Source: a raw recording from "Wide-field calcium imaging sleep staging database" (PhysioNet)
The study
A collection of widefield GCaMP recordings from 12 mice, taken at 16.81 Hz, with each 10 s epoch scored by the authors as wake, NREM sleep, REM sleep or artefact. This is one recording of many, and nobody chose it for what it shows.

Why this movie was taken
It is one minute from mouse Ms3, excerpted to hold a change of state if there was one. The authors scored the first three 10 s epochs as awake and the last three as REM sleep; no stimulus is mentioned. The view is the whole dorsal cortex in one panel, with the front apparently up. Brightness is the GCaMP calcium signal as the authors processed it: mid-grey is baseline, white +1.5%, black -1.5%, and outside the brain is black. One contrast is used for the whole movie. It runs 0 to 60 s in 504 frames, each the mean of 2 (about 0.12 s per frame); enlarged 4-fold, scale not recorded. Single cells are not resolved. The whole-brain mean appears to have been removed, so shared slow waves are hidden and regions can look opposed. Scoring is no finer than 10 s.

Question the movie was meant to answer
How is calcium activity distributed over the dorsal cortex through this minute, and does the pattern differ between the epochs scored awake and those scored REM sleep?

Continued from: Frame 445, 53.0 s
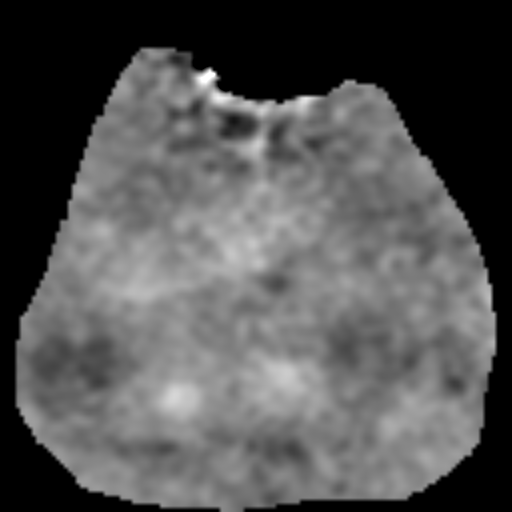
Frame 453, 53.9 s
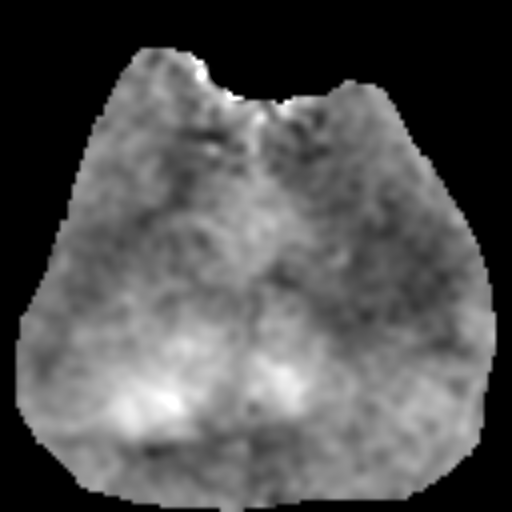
Medial visual or retrosplenial networks activate strongly in both hemispheres while somatosensory and lateral frontal-motor cortex quietens, the REM-scored pattern of 35 and 43 s in its fullest form so far. GCaMP in the paired medial patches climbs from 53.0 to 53.4 s and stays high. In the hemisphere that has usually shown deeper lulls, lateral visual cortex crosses baseline at about 53.2 s and reaches +0.4 to +0.5% by 53.9 s, ending a deficit that had lasted most of the minute, while the somatosensory rise fades. Near-matched onset favours common thalamic or cholinergic drive, with each side's local circuits setting its spread. If the patches include retrosplenial cortex, they fit the visual and retrosplenial activation described in REM sleep (PMC9653484) better than the medial lull at 32.9 s did.

The anterior-lateral deficit builds as the patches do, from near zero at 53.0 s to about -0.4% at 53.4 s and -0.6% at 53.9 s, strongest in the usually less affected hemisphere, so that asymmetry is not fixed. Mean removal could contribute slightly but would not select this area; reduced body input is a plausible cause. The quick return of the midline motor-cingulate signal leaves its origin open.

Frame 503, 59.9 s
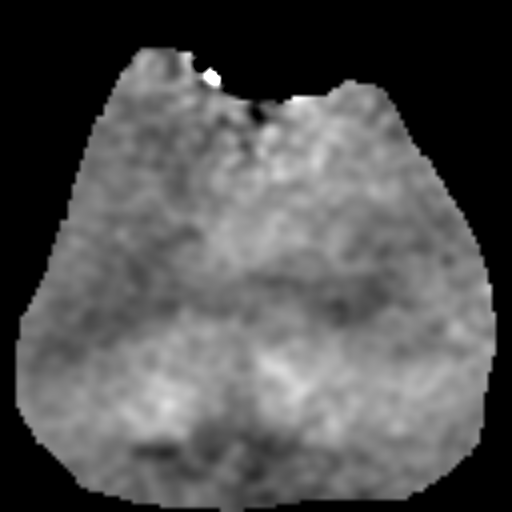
Medial visual or retrosplenial networks stay active in both hemispheres through the last REM-scored epoch, with no return of the wake-like posterior lull. GCaMP in the paired patches is strongest, around 1%, at 56 to 58 s, then fades but remains raised at 59.9 s. Somatosensory cortex stays low on both sides, deepest on one side near 56.2 s (about -0.8%), and the deficit shrinks afterwards to a lateral band and a compact parietal focus. The patches remain bright at 57.9 s as that deficit eases, so mean removal alone does not link the two; sustained internal drive to visual networks is probable. Frontal-motor cortex recovers as the patches fade, by about 0.7% on one side, too much for simple mean removal, so front and back again seem opposed. The low strip behind visual cortex may be venous sinus or midbrain.

Across the minute, wake-scored cortex mostly sits in a posterior low state with brief releases, and this outlasts the scored boundary by about 10 s. REM-scored cortex then increasingly favours posterior activity beside somatosensory quiet, resembling the occipital-high, sensorimotor-low REM pattern described in other mice (PMC9653484). The change was gradual and interrupted, and one transition cannot show that REM caused it.

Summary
The dorsal cortex works as coupled regional networks. Callosal fibres and shared thalamic and neuromodulatory input tie the hemispheres together, and local circuits shape each side's response. GCaMP reports their pooled calcium, here relative to the whole-brain mean.

In wake-scored time, medial parietal and retrosplenial cortex sat in a bilateral low state (about -0.5%, down to -1% at 13.6 s) in more than four fifths of frames. Brief releases of 0.1 to 0.8 s interrupted it (3.0, 9.3, 15.2, 16.9–17.7, 27.6 and 28.7 s), rising above baseline at 3.0, 27.6 and 28.7 s. Medial areas of the two hemispheres moved together without measurable lag, although the low area spread wider into visual cortex on one side. Releases usually came with motor dips too large for simple mean removal, and sometimes with raised somatosensory cortex.

The medial low state outlasted the scored boundary by about 10 s, until roughly 40 s. One side's lateral visual cortex had already been rising since about 20 s. Visual activity strengthened at 34.4–36.9 s, lapsed, and switched up in both hemispheres at about 41.5 s, lasting to about 48 s medially. The other side's lateral visual cortex stayed mostly low until about 53 s. Medial visual or retrosplenial patches then strengthened, peaked near 1% at 56–58 s and remained raised at 59.9 s, beside quieter somatosensory cortex.

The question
The movie answers this partly. Activity is regional, broadly bilateral and changeable in both states. Wake-scored cortex is dominated by the posterior low state (0.0 s), with brief releases and motor dips (15.3, 28.9 s). REM-scored cortex increasingly favours raised visual or medial posterior activity (41.7 s), often with a somatosensory-parietal deficit in front (59.9 s). Other work describes a similar occipital-high, sensorimotor-low pattern in REM sleep, emerging gradually before it (PMC9653484).

The change does not fit the scores sharply: the first REM-scored epoch looks largely wake-like medially, and lateral visual activity on one side began in wake. In another recording from this mouse, wake again showed low medial posterior cortex and REM showed it raised, but that rise began in an NREM-scored epoch, and the rest of the REM map differed. With one transition here, 10 s scoring, no view of behaviour and the global signal apparently removed, the movie shows a relative redistribution. It cannot show absolute activity changes or that REM caused them.

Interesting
1. The hemispheres differ in their lateral visual cortex but switch together. One side was mostly raised from about 20 s, the other mostly low until about 53 s, yet at 41.5 s both jumped upward within about 0.2 s. A shared drive may act on different local states. I am confident of the timing, less of its cause. Bilateral electrodes, eye tracking and repeated transitions could test this, and silencing callosal input could test coupling.

2. Somatosensory cortex quietened while visual networks stayed active (about 35, 43 and 54–57 s). REM may favour internally driven visual activity while body input is reduced. Confidence in the pattern here is moderate, but low in its generality: in the same mouse's other REM recording, somatosensory cortex of one hemisphere was raised instead. Unsubtracted, haemodynamically checked signals, twitch and whisker video, and thalamic recordings would test it.

3. Scored wake passes directly to REM, which is uncommon in mice (PMC7758068), and the medial low state persists past the boundary. Some wake-scored time could be drowsy or transitional sleep, or the REM score could start early; confidence is low. EEG, EMG and pupil recordings scored at one-second resolution, with the global signal restored, would test it.

